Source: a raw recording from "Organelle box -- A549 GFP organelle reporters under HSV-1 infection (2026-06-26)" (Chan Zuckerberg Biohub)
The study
Live A549 human lung adenocarcinoma cells, each well carrying one GFP-tagged organelle marker, are filmed uninfected or infected with mCherry-tagged herpes simplex virus 1 (HSV-1) at MOI 3, on a spinning-disk confocal.

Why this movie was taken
It is one of 9 uninfected control fields (all well A2) for this marker, to compare with 32 infected fields (wells B2, C2). It was not chosen for what it shows and may be uneventful. Four panels show one field: top left, GFP-tagged H2BC21, a chromatin marker (the archive's maximum projection, which may not span the cells' whole depth); top right, label-free phase, one plane; bottom left, the virus's mCherry channel, one plane (no virus was added here); bottom right, Hoechst (DNA), one plane. Scale 0.352 µm per pixel. Seven frames, at 0, 3, 6, 9, 12, 15 and 18 h after virus was added to the infected wells; cells can move, divide or detach unseen between frames. Fluorescence is shown with gamma 0.7 and fixed contrast, and the brightest parts can saturate. Bleaching, drift and focus are not corrected. Fields of one well may overlap and are not independent replicates.

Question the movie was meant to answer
Without virus, what do the cells, their chromatin marker and their DNA stain look like over 18 h, and what, if anything, changes?

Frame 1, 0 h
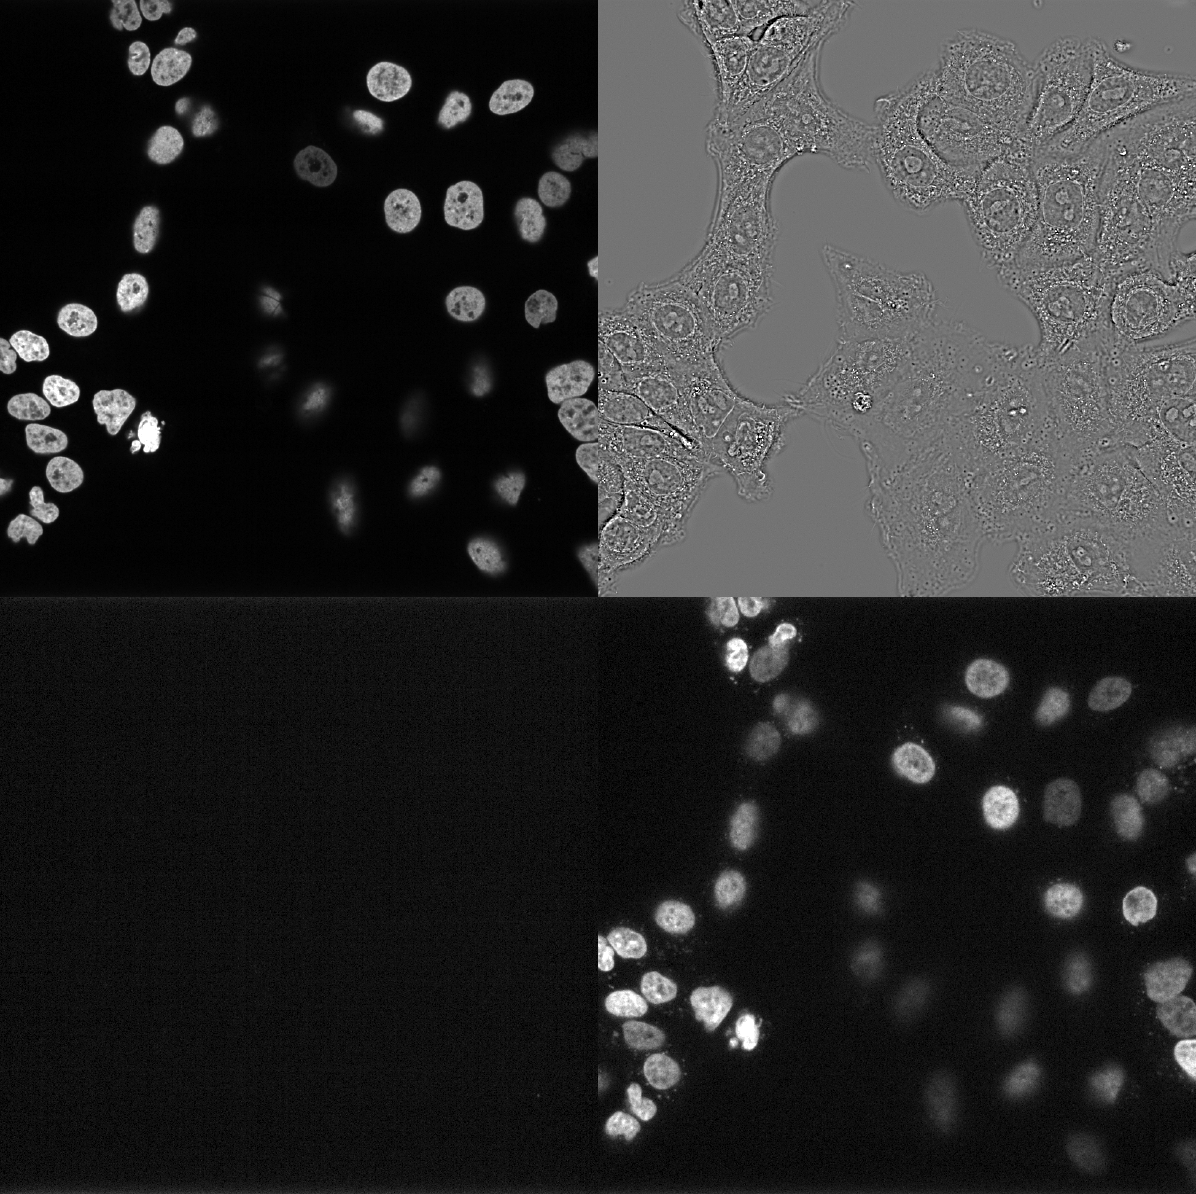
These A549 lung carcinoma cells are growing as an epithelial sheet that has not yet closed: phase shows cells joined in islands and a narrow bridge around bare substrate, which takes up nearly 30% of the field. H2BC21 is a core histone, so its GFP tag rides in nucleosomes and reports chromatin packing, while Hoechst reports DNA directly. In other work, HSV-1 builds replication compartments in the nucleus and pushes host chromatin to its rim (PMC5378911). This uninfected field shows what nuclei do without that pressure, including division, migration and any spontaneous death.

At 0 h most cells are in interphase. Their H2B fills oval nuclei with a fine texture, interrupted by dark holes that match nucleoli in phase, where ribosome production excludes most chromatin. One nucleus has under a third of the typical H2B but above-average Hoechst, so tag level varies between cells independently of DNA. Several nuclei in the left island are lobed, probably reflecting the unstable genome of this tumour line. Beside them, one cell holds saturated, clumped chromatin with small satellite fragments, bright in both labels. In phase it is spread and attached, neither rounded like a normal mitotic cell nor shrunken and blebbing like a typical apoptotic one. A disordered mitosis, with chromosomes left off the main mass, fits at least as well as early apoptosis; one frame cannot settle it. The faint, blurred nuclei of the broad, flat central cells probably lie out of focus, so their dimness says little about chromatin. The mCherry channel is empty, as expected without virus.

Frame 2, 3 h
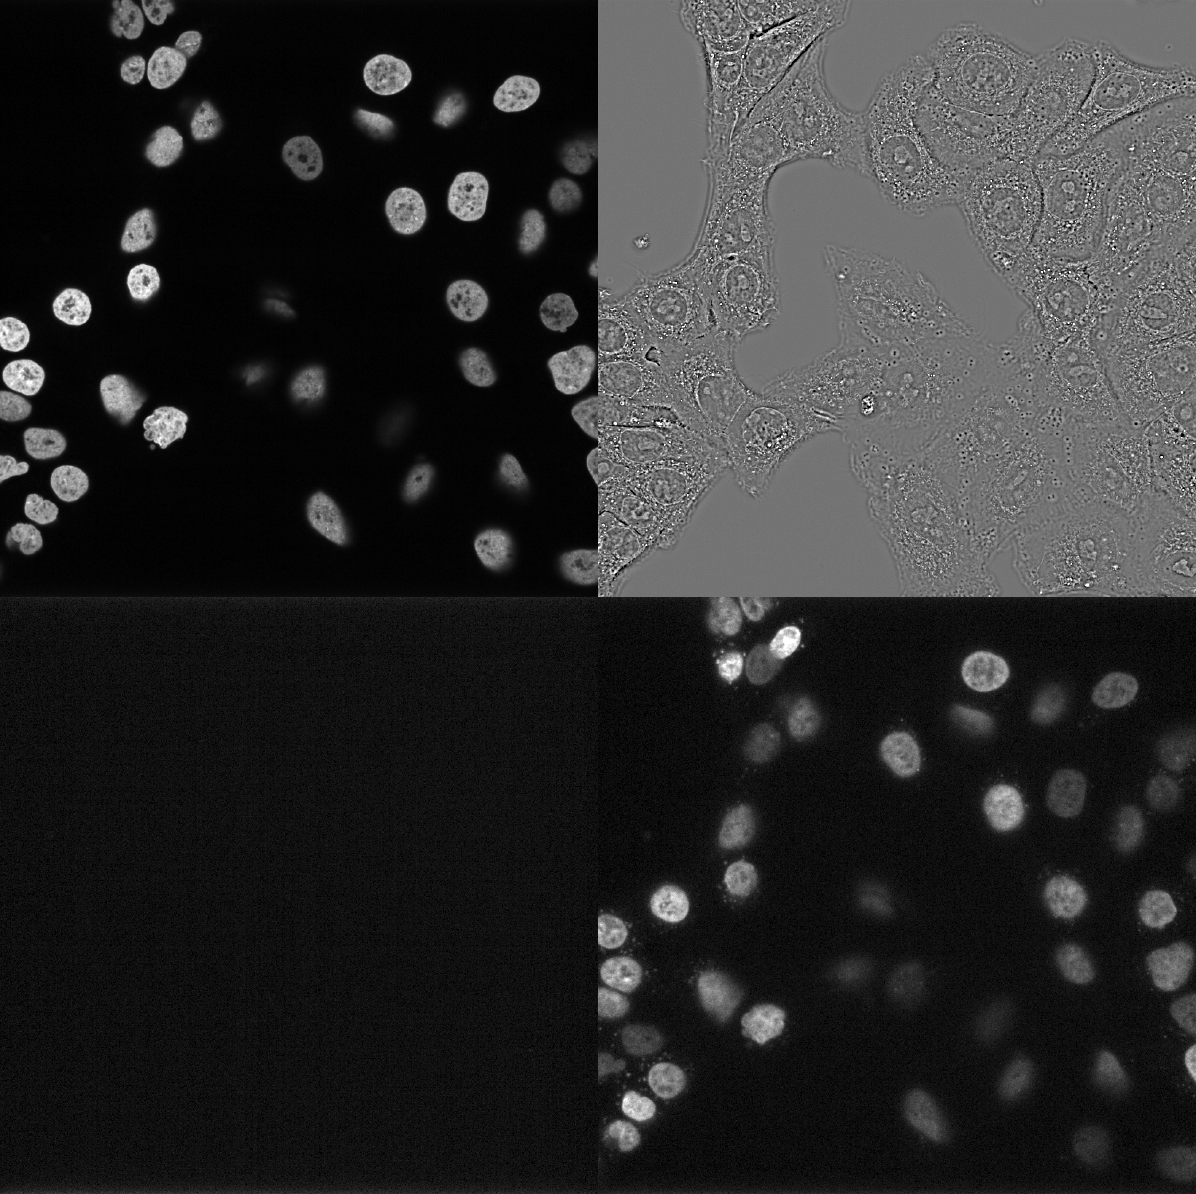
The cell with clumped chromatin has survived: its chromatin has loosened into one large, heavily lobed nucleus with a small satellite body beside it, and phase shows the cell still attached and spread. Apoptotic condensation does not normally reverse like this, so the cell was more likely in mitosis, with chromosomes off the main mass. No second daughter nucleus appears nearby, so it probably slipped out of mitosis or failed to separate its chromosomes, and the envelope re-formed around scattered groups. The satellite is probably a micronucleus. The 3 h gap hides the actual exit.

Elsewhere, interphase nuclei keep their fine H2B texture and nucleolar holes while cells shift a little. The weak-H2B nucleus is still among the weakest, but its H2B has risen about 1.7-fold while the typical nucleus dimmed slightly. Its Hoechst fell along with the others', so this cell is probably adding tagged histone rather than coming into better focus. Several central nuclei look sharper and others more blurred in both labels, which fits a focus change rather than chromatin remodelling. The mCherry channel remains empty.

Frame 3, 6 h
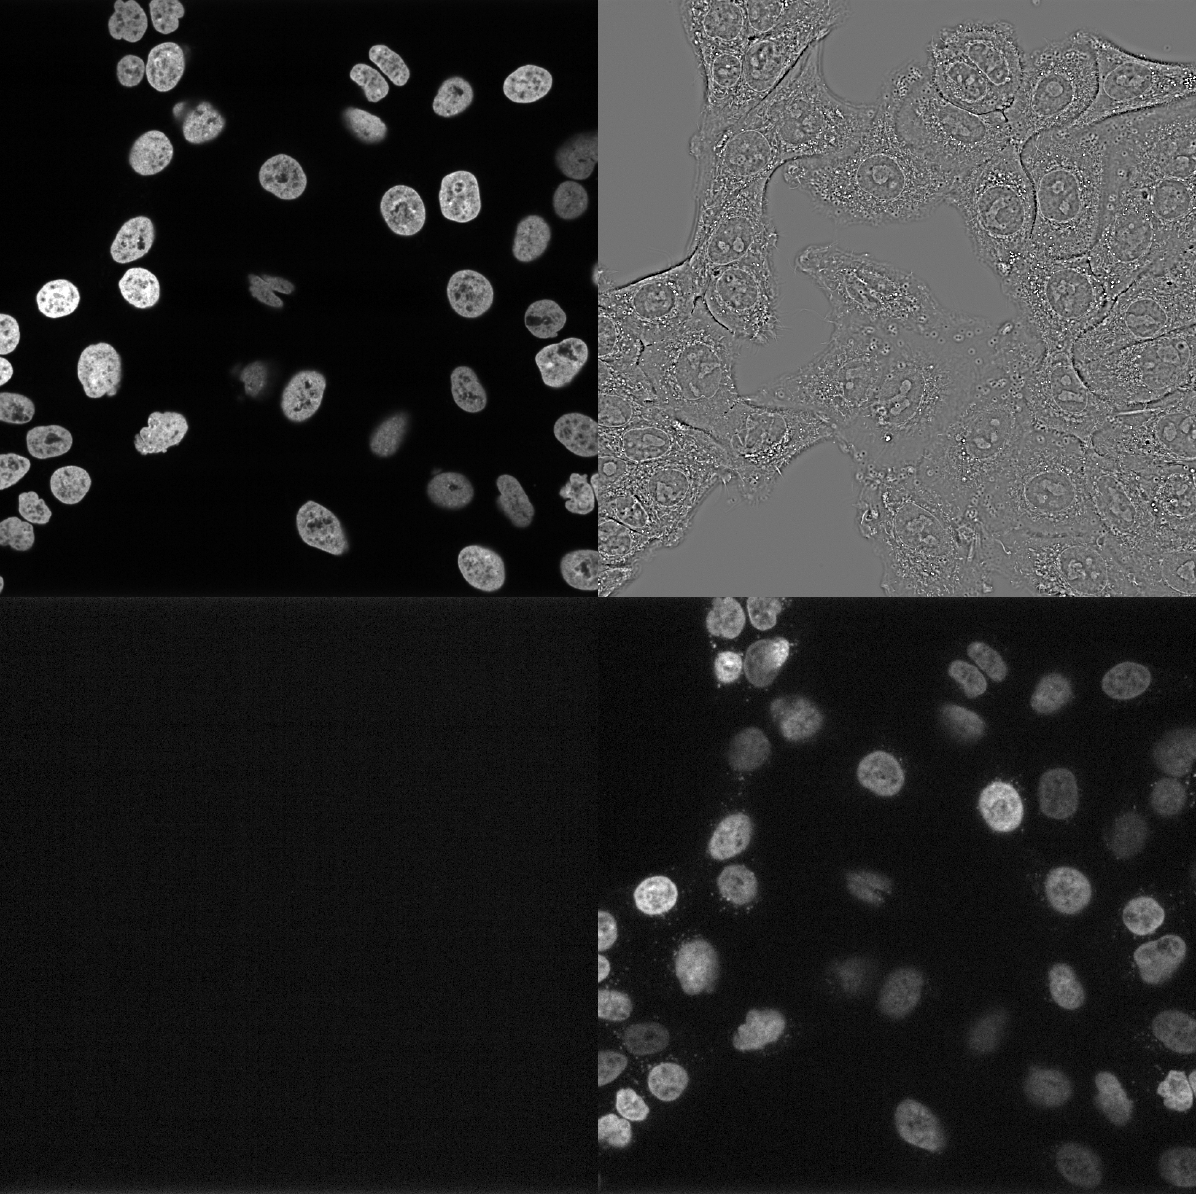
Cells completed at least one division in this interval, probably two. In the upper island, a large round nucleus at 3 h is replaced by two smaller ones side by side, matched in H2B and Hoechst; in phase they lie in a compact pair with a boundary between them. At the right edge, a strongly Hoechst-stained nucleus gives way to a small crinkled nucleus, equally strong in Hoechst, with a partly hidden partner against it, probably new daughters, though the field edge cuts the pair. Chromatin has already decondensed, so both mitoses fell within the 3 h gap. The heavily lobed nucleus stays single, lobed and in interphase, supporting failed segregation there.

The former weak-H2B cell has moved about 10 µm toward bare substrate and spread a broad edge over it. Its H2B now matches its neighbours', nearly three times its 0 h level. Its nucleus has flattened to a larger area and its Hoechst has dimmed only as the whole field has, so flattening or focus cannot explain the rise; new tagged histone probably does.

Many nuclei show crisper H2B texture and nucleolar holes, and a central one resolves as deeply cleft. Phase sharpens there too, so focus probably explains much of this. The mCherry channel remains empty.

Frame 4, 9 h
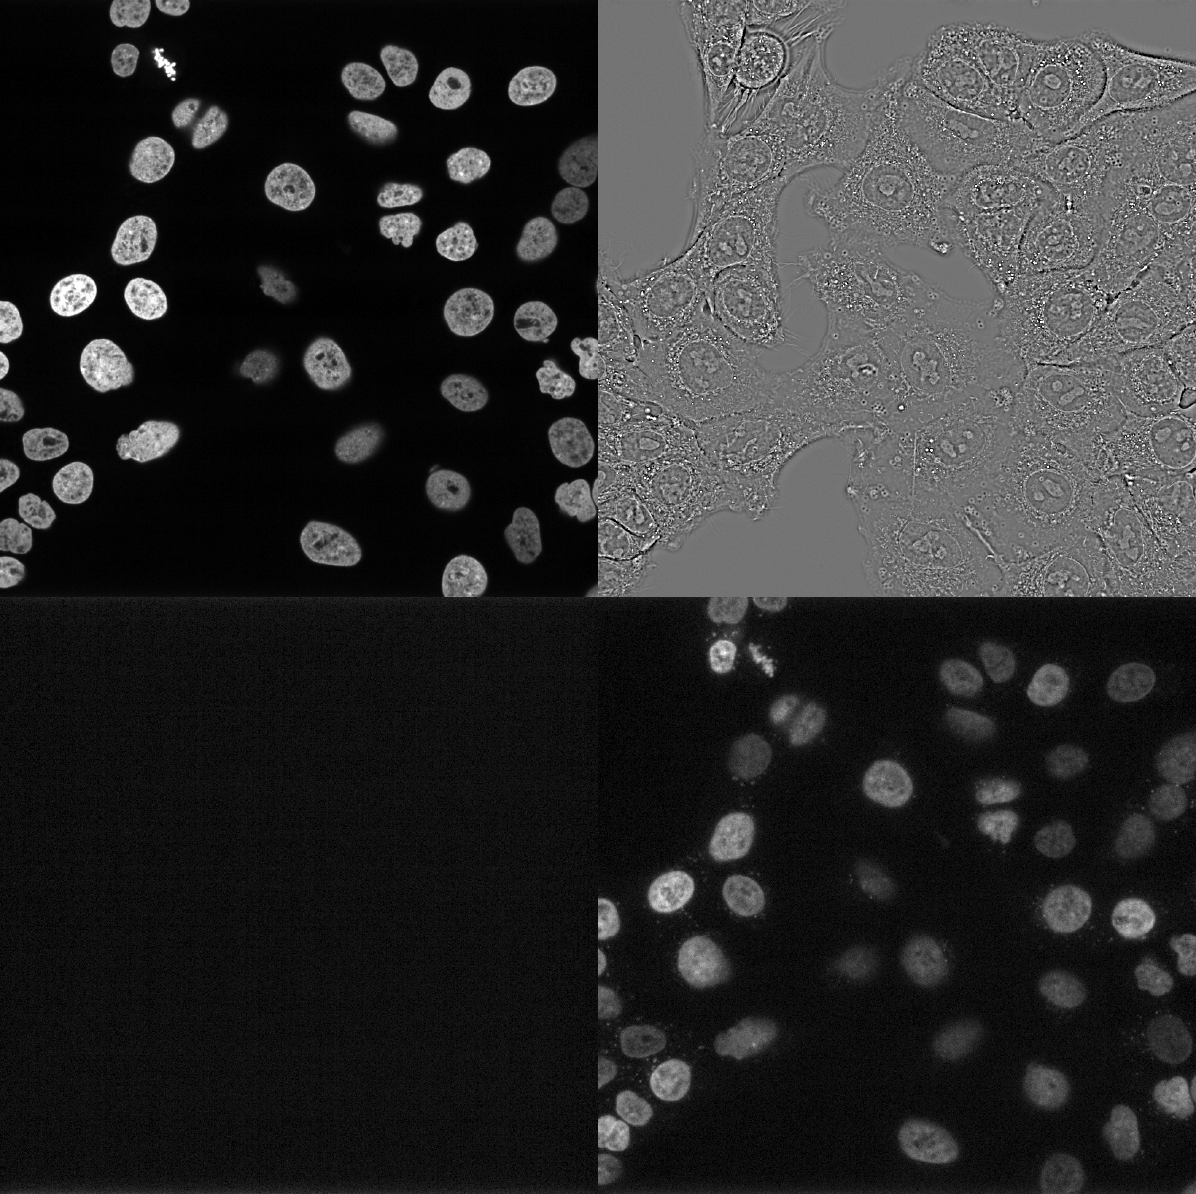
More divisions finish in this interval, so these uninfected cells are cycling actively. One cell in the upper left island is caught in mitosis: it has rounded up in phase, with taut fibres around it that are probably retraction fibres. Its H2B and Hoechst condense into one narrow, ragged band, probably a metaphase plate seen edge-on.

In the upper right sheet, two neighbouring nuclei have become four smaller ones. Hoechst helps assign parents: the brightly stained nucleus probably gave the close pair, the dimmer one the separated pair. One daughter of the close pair is budded, which can be a stage of envelope reassembly after mitosis, though uneven chromosome segregation could also do it. Near the right edge, two small lobed nuclei replace one large nucleus, probably a third division, though a cell could have moved in. The adjacent nuclei below the mitotic cell are probably not new daughters: a second, smaller body already lay there at 0 h and 6 h, so it has more likely shifted into focus.

The heavily lobed nucleus remains single, more elongated but uncondensed. Cells around the central bridge have spread and narrowed the bare gap; bare substrate is now about 17% of the field. The mCherry channel stays empty.

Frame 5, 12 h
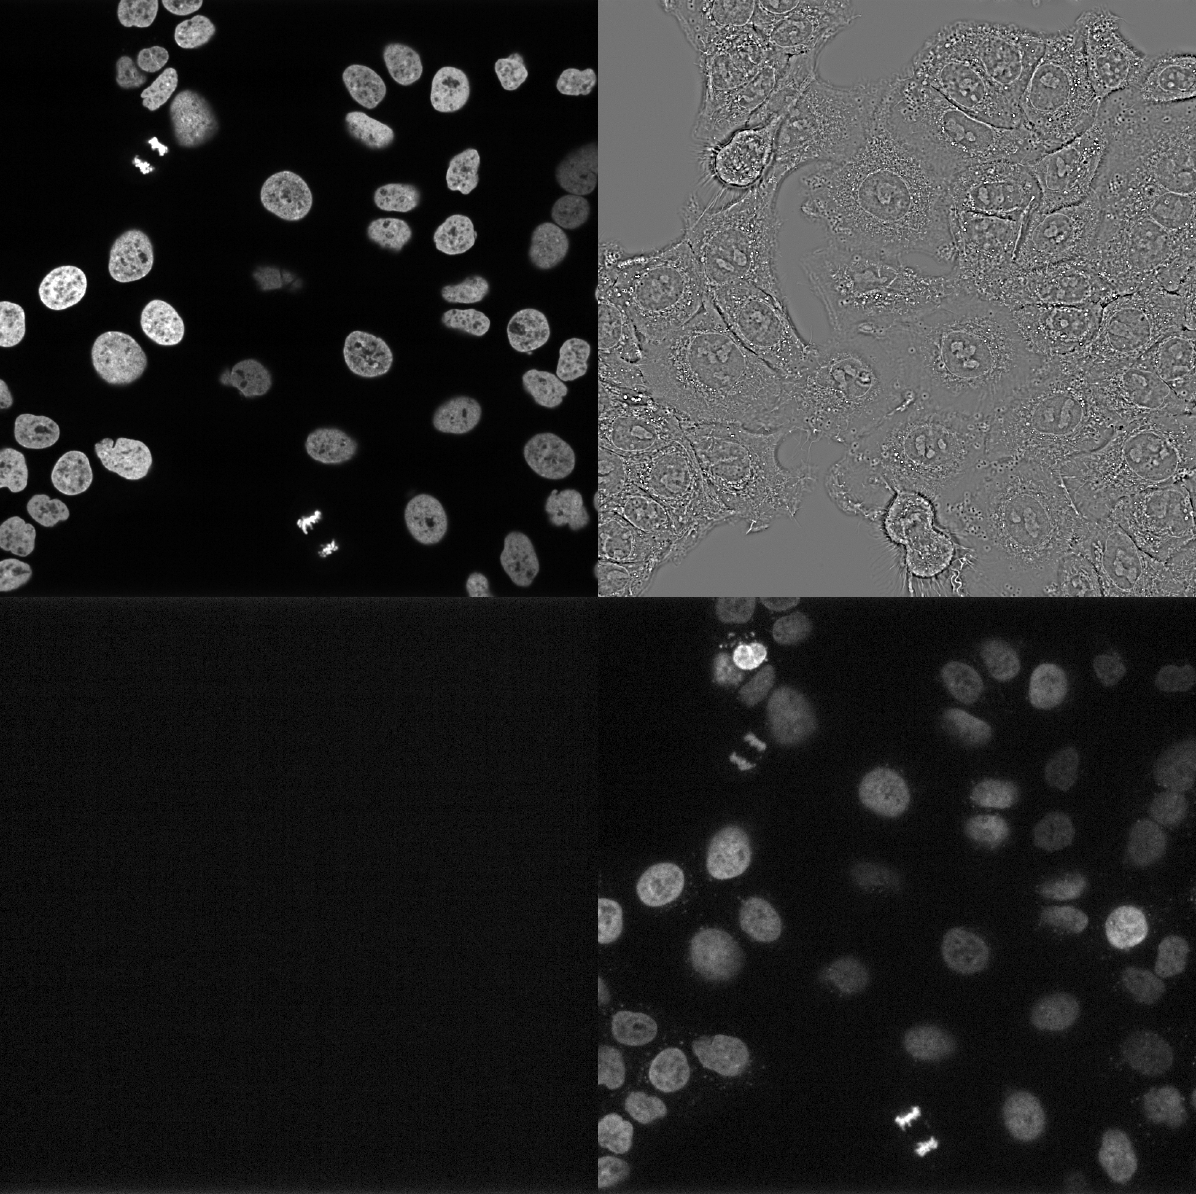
Mitosis continues, and two cells are caught separating their chromosomes. In the lower centre, a cell with an interphase nucleus at 9 h now has two compact, ragged chromatin masses in H2B and Hoechst, about 12 µm apart. Phase shows it pinched at the waist, so a furrow, presumably actomyosin-driven, is already dividing the cytoplasm. In the upper left island, a rounded cell with masses about 9 µm apart and no clear furrow is probably slightly earlier, in anaphase. Both went from interphase to segregation within 3 h.

The 9 h metaphase plate is gone and only decondensed nuclei lie nearby, so that cell probably divided, though its daughters are hard to assign. In the right sheet, one large nucleus has become two matched ones; near the upper right edge, two smaller nuclei replacing one suggest another division.

The budded daughter and the lobed right-edge nuclei have grown smoother, which fits normal post-mitotic nuclear reassembly. The heavily lobed nucleus, by contrast, remains single and cleft. Cells keep closing the central gap, and mCherry stays empty.

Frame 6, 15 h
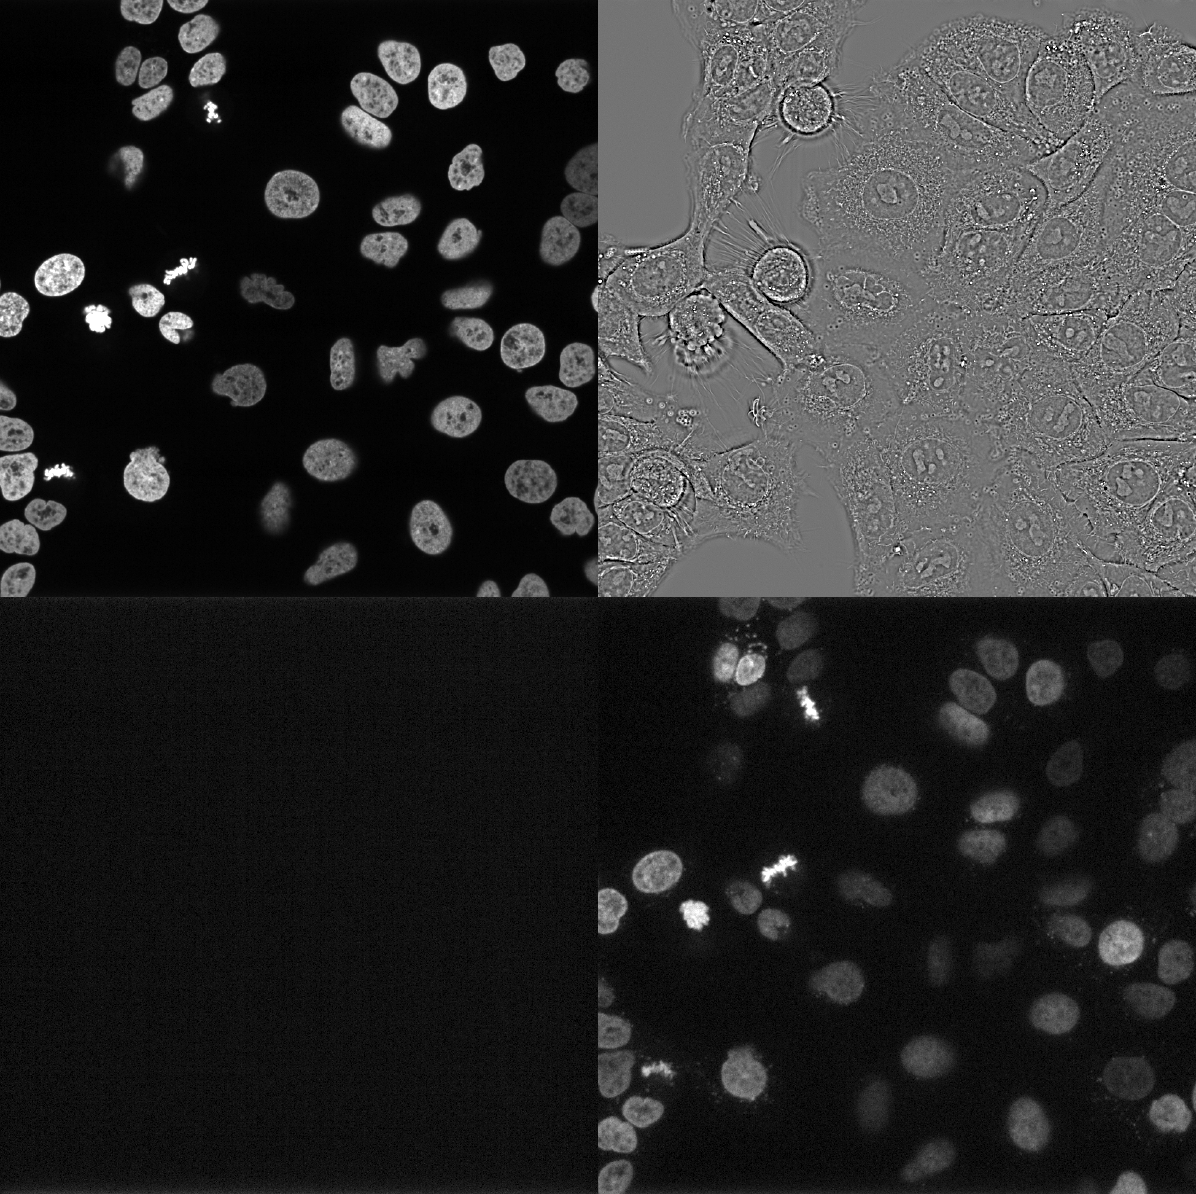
Mitosis peaks among the frames so far: four cells are condensed at once, while both cells that were segregating chromosomes at 12 h have left mitosis. The lower-central pair now has decondensed nuclei in separate, spread cells, so decondensation and re-adhesion took under 3 h. The upper-left pair has also decondensed, though its daughters are hard to assign.

Three cells carry ragged, plate-like chromatin in H2B and Hoechst, fitting metaphase or late prometaphase. A fourth has a knobbly disc, probably a plate seen face-on or a prometaphase rosette. Its surface blebs, but chromosome-like projections favour mitosis over apoptosis. As left-island cells round up on retraction fibres, they withdraw from the substrate and reopen bare patches, locally reversing closure.

A pair beside them and another in the centre probably replaced single nuclei; one central daughter is lobed, which may be temporary. The heavily lobed nucleus stays single, now round with a cluster of buds. mCherry remains empty.

